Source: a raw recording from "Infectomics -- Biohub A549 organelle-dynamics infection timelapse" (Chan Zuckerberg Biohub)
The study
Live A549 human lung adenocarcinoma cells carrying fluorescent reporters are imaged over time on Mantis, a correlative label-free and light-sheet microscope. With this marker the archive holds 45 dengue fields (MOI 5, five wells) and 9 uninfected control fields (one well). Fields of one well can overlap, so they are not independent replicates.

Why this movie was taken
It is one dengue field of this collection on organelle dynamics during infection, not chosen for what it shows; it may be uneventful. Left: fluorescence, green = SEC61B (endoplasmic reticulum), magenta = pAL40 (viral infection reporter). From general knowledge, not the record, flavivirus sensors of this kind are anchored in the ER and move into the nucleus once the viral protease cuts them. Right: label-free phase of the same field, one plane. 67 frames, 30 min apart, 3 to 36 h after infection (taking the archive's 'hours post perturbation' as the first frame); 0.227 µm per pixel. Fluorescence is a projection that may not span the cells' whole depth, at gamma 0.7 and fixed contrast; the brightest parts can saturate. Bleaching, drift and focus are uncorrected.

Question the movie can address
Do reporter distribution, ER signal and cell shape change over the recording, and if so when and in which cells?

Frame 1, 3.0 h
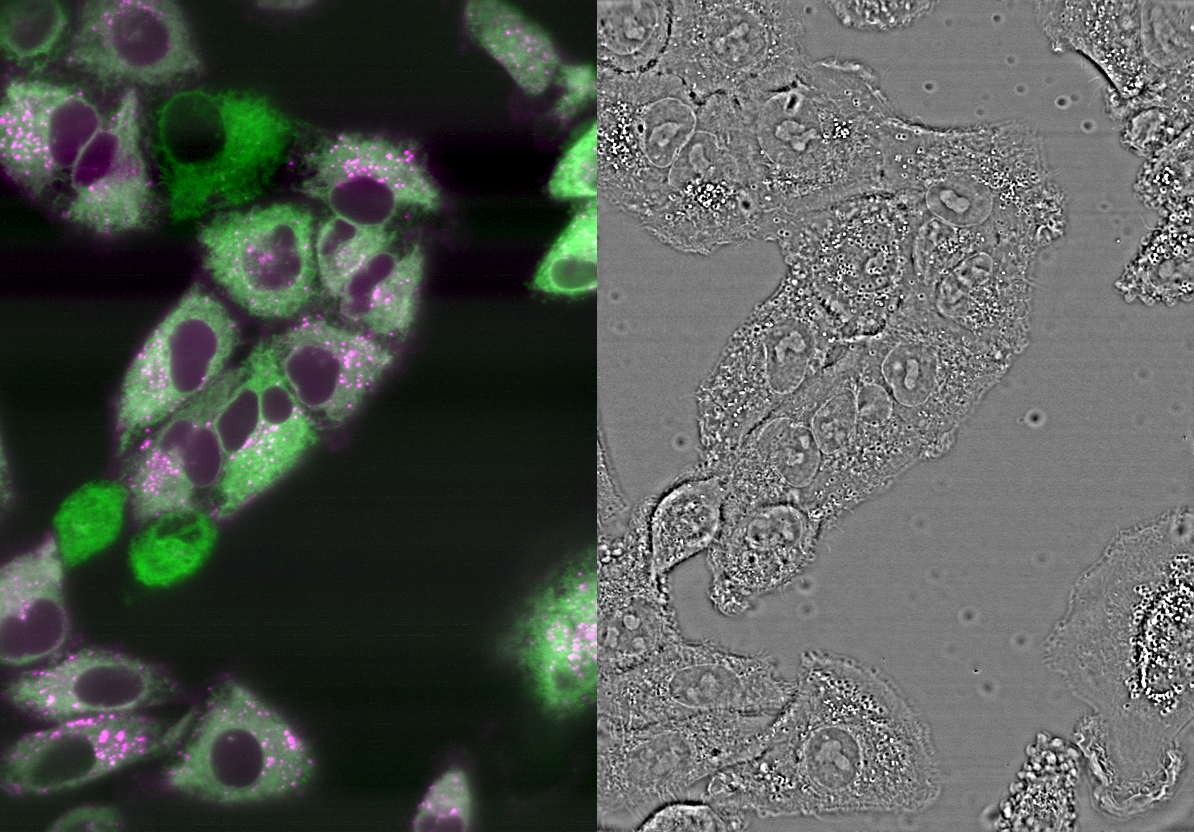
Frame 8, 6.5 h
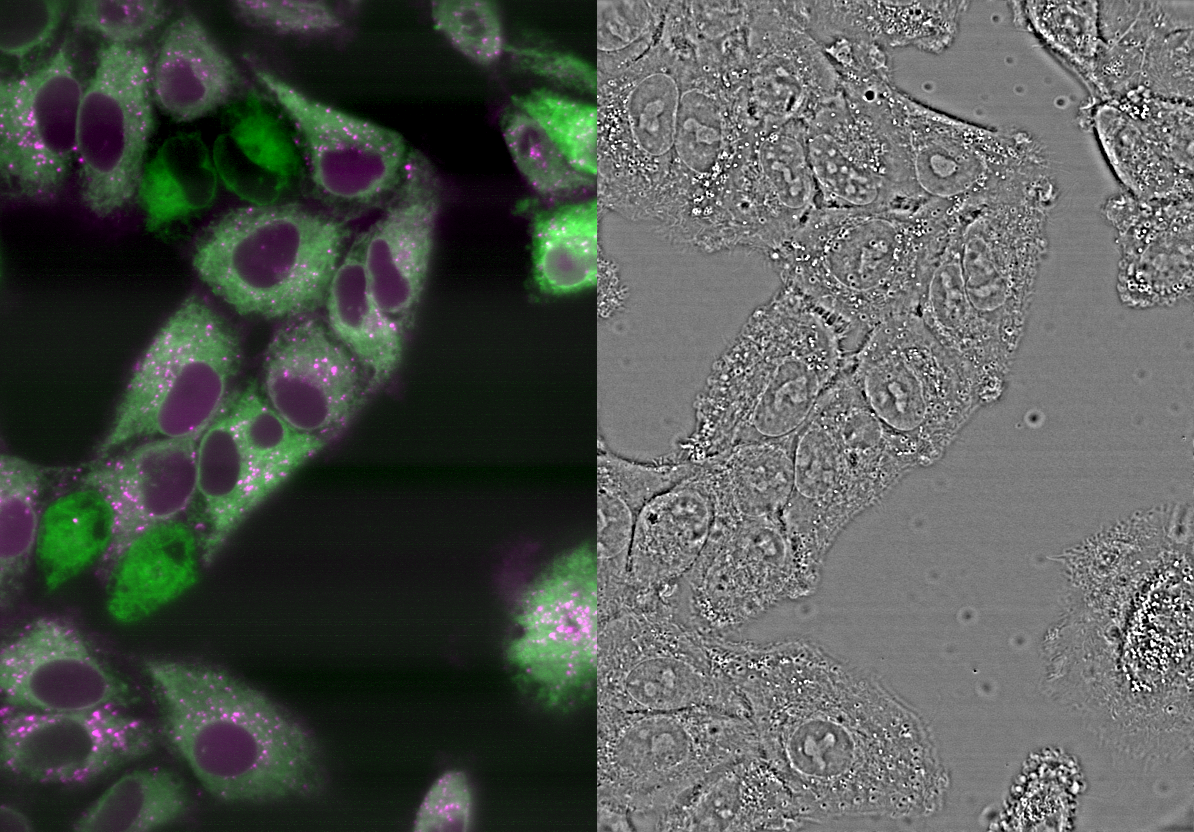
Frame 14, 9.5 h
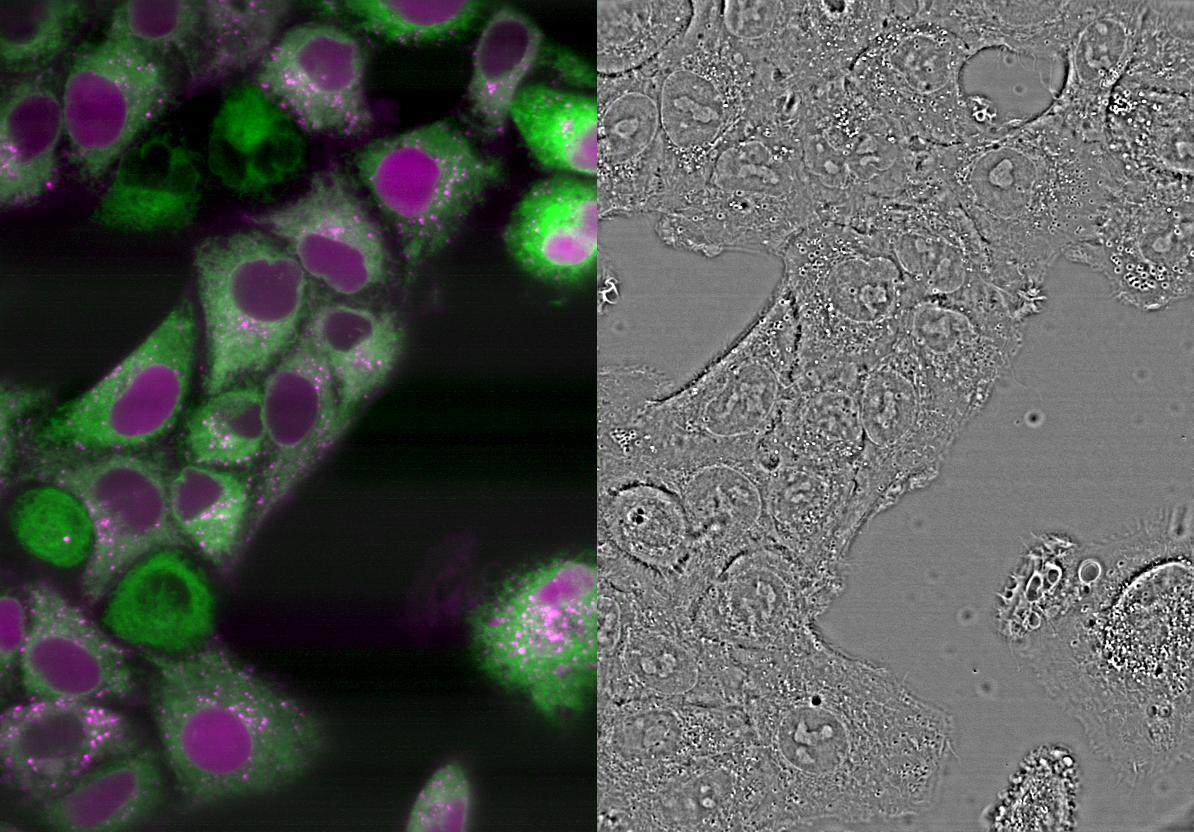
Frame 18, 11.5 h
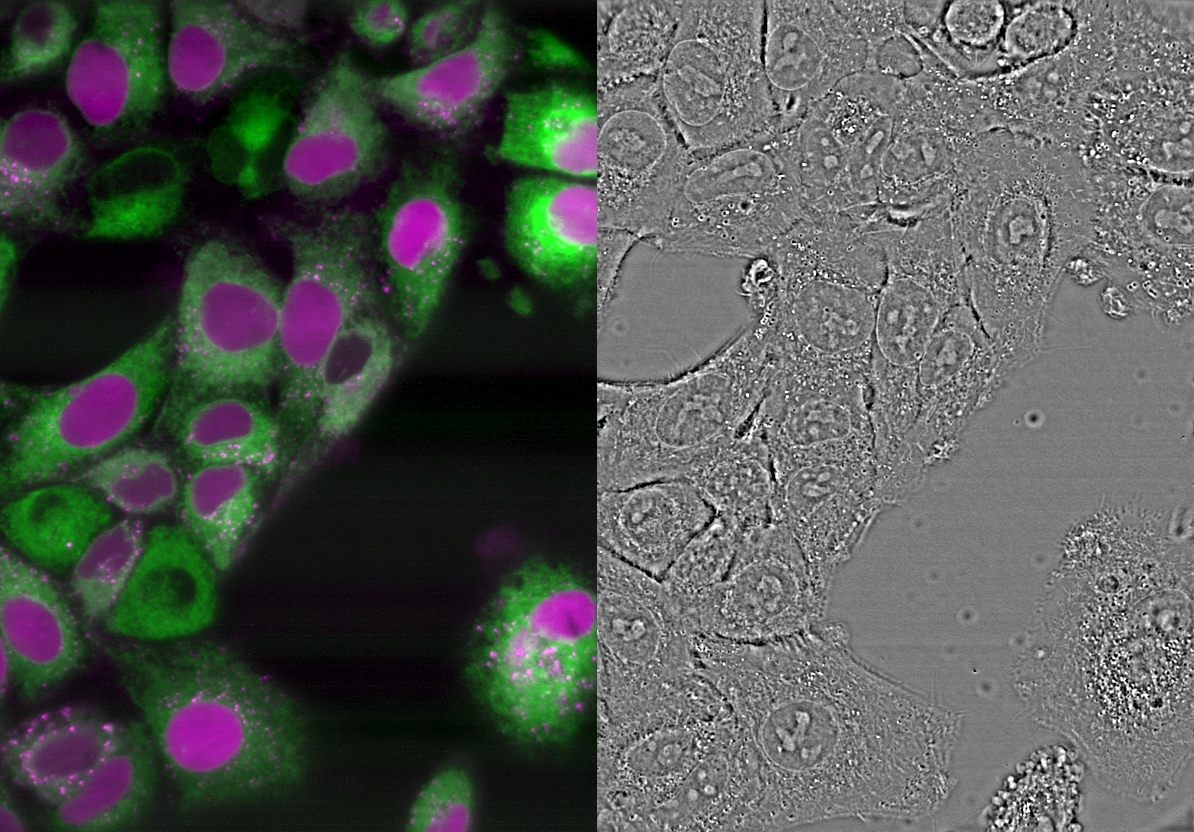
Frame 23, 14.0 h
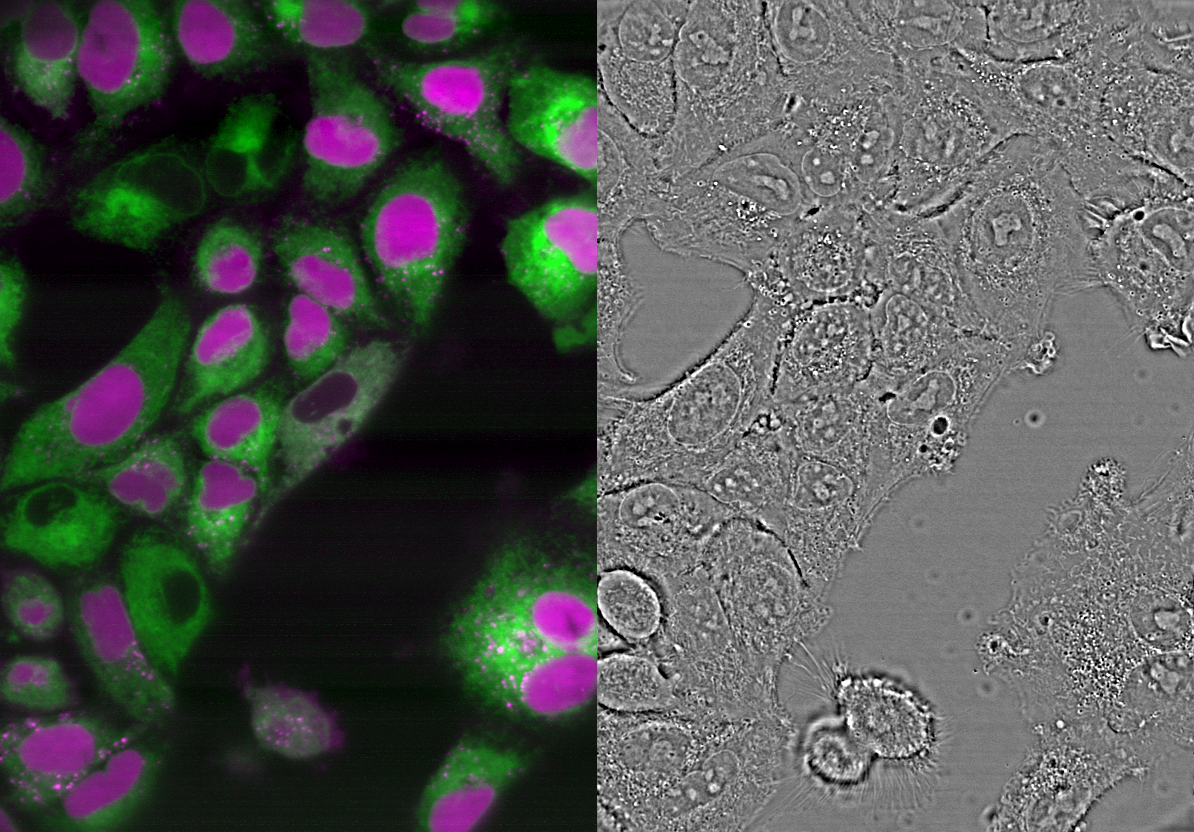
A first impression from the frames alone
One reporter-rich cell cleaves pAL40 about 10 h or more after its neighbours, and only weakly. Seen: this cell keeps ample cytoplasmic pAL40 and a dark nucleus while touching neighbours fill their nuclei by about 11.5 h. Its nucleus drifts up only from about 21 h and matches the cytoplasm near 27 h. The daughters inherit that modest level and remain the only cells with an ER-like mix of both reporters at 36 h. Inference: it may be infected late (second round), hold replication at low level, carry poorly cleaved reporter, or leak some free reporter. At MOI 5 a cell that escapes the first wave but slowly turns positive is a useful case for cell-intrinsic restriction.

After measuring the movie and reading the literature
One dengue-exposed cell switches late, slowly and incompletely
In a dengue-treated culture where nearly every sensor-bearing cell moved its infection sensor into the nucleus by about 13 hours, one cell began only between about 16 and 21 hours, filled roughly ten times more slowly, and left two daughters still only about half-way at 36 hours.

This rests on one lineage, and nothing in the movie proves it is infected: there is no viral stain, no entry block and no raw 3D stack.

The sensor sits on the ER until the viral protease frees it to enter the nucleus (general knowledge). In this field median nuclear-to-cytoplasmic ratio (N/C) rises from 0.6 at 8 h to 2.15 at 13 h, when 1 of 18 detected reporter-bearing nuclei is still below 1. The three other dengue wells behave alike. One cell at the island's right edge does not.

I followed it to its mitosis at 28 h, then both daughters. Three of 3 tracked neighbours fill at 0.04-0.10 linear units per hour; this cell fills at 0.0057, 7-18 times slower. N/C goes from 0.40 to about 0.8 before division; daughters' medians are 0.93 and 0.91.

Onset is uncertain. Nuclear red turns at 16 h, but nuclear green rises with it until 20.5 h, so early gain may be haze. Red over green in the nucleus rises only after about 21 h, as the first reader said, to 3.6 at 27.5 h. A projection that misses part of the cell, or a change in thickness, could produce part of this; it is unlikely to give the later rise, when green falls as red climbs. Scattered light adds about 0.01.

Against the reading: nuclear red only regains its 3 h level; the red/green double ratio shows no clear rise; one daughter drifts down. About 10 of 44 uninfected tracks rise a little, though 0 of 44 as steeply, by a comparison that favours the chosen cell. The parent's 0.83 lies inside the uninfected extremes; 0 of 1,890 uninfected measurements reach 0.9, which the daughters clear narrowly.

In well A3 one reporter-rich cell lagged its neighbour, crossed N/C 1 after dividing at about 14 h, and then filled. Delay without completion was seen in 0 of the 3 other dengue fields; detection misses nuclei, so this is no rate.

Inferred: late, low protease activity, about 0.55. Restriction and second-round infection are untested causes within that; reporter leak or poorly cleaved reporter would replace it.

The record has no paper. The nearest study uses a similar reporter: onset at about 8 h, mean half-maximum at about 14 h, no rise in mock cells over 20 h. Variable dengue RNA and stalled HSV-1 infections are known. What is left is one live lineage, incomplete at 36 h through a division: a new case of a known kind.

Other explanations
1. Second-round infection (about 0.2, within the 0.55). For: onset 7-13 h after the neighbours. Against: does not by itself explain the low slope.
2. Cell-intrinsic or interferon-induced restriction (about 0.15, within the 0.55). For: low slope, incomplete at 36 h, division. Against: nothing in the movie measures it.
3. Uninfected cell slowly accumulating free or clipped NLS reporter (about 0.25). For: small signal, N only regains its 3 h value, small N/C rises also occur in uninfected tracks. Against: 0 of 1,890 uninfected measurements at 0.9 or above; 0 of 44 tracks as steep.
4. Normal infection with poorly cleavable reporter (about 0.1). For: cytoplasmic pool persists. Against: does not predict such a late turn.
5. Optical or projection effect: haze, change of cell thickness or focus (about 0.1 for the whole effect). For: nuclear green rises with red at 16.5-20.5 h; the projection may not span the cell. Against: from 20.5 to 27.5 h nuclear green falls (0.059 to 0.040) while red rises (0.112 to 0.142).

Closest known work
PMC9640912 (opened; nearest): ER-anchored, NLS-tagged, protease-cleaved reporter with ER marker, DENV at MOI 10 in U2OS, 20 h. Same: translocation from about 8 h, no rise in mock cells; 50% of maximum at about 14 h on average, with per-cell half-times in Fig. 7D (caption only read). Differs: A549, 36 h here; passages read describe no late-slow cell or daughters. Left as new: one lineage, still incomplete at 36 h through a division.
PMC5826272 (opened passages): DENV/ZIKV single-cell RNA-seq in Huh7 at MOI 1 and 10 (DENV); wide variation in viral RNA per cell. Same: low-virus cells at high MOI. Differs: snapshots, no tracking or protease readout.
PMC10901367 (opened passages): single-cell HSV-1; lower dose gives slower kinetics and 'stalled' infections. Same kind of behaviour, different virus and cells.
PMC6715738 (opened passages): flavivirus inhibition after unfolded-protein-response priming; a possible mechanism, untested here.
PMC8402812 (not opened, abstract): review of infection variability.

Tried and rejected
Scattered light from bright neighbours as the whole cause: reporter-negative nuclei stay at 0.014-0.030.
Out-of-focus cytoplasm as the whole cause: nuclear green falls while red rises from 20.5 to 27.5 h; for 16.5-20.5 h it is not rejected.
Identity swap: followed through adjacent frames 1-18 and mask overlays; the nucleus next to it (S) converts at 8-9.5 h. Whether the two are sisters cannot be told, as no division is on film.
Automated detection also picks up gaps between cells, so late candidates with N/C below 1.25 were viewed one by one; in the main field those below 1 were this lineage, and frame-67 daughters read about 1.0.
My earlier claim that a 21 h onset is refuted is withdrawn: 16 h by N or N/C, about 21 h by red over green in the nucleus.
A first script failed on an import.

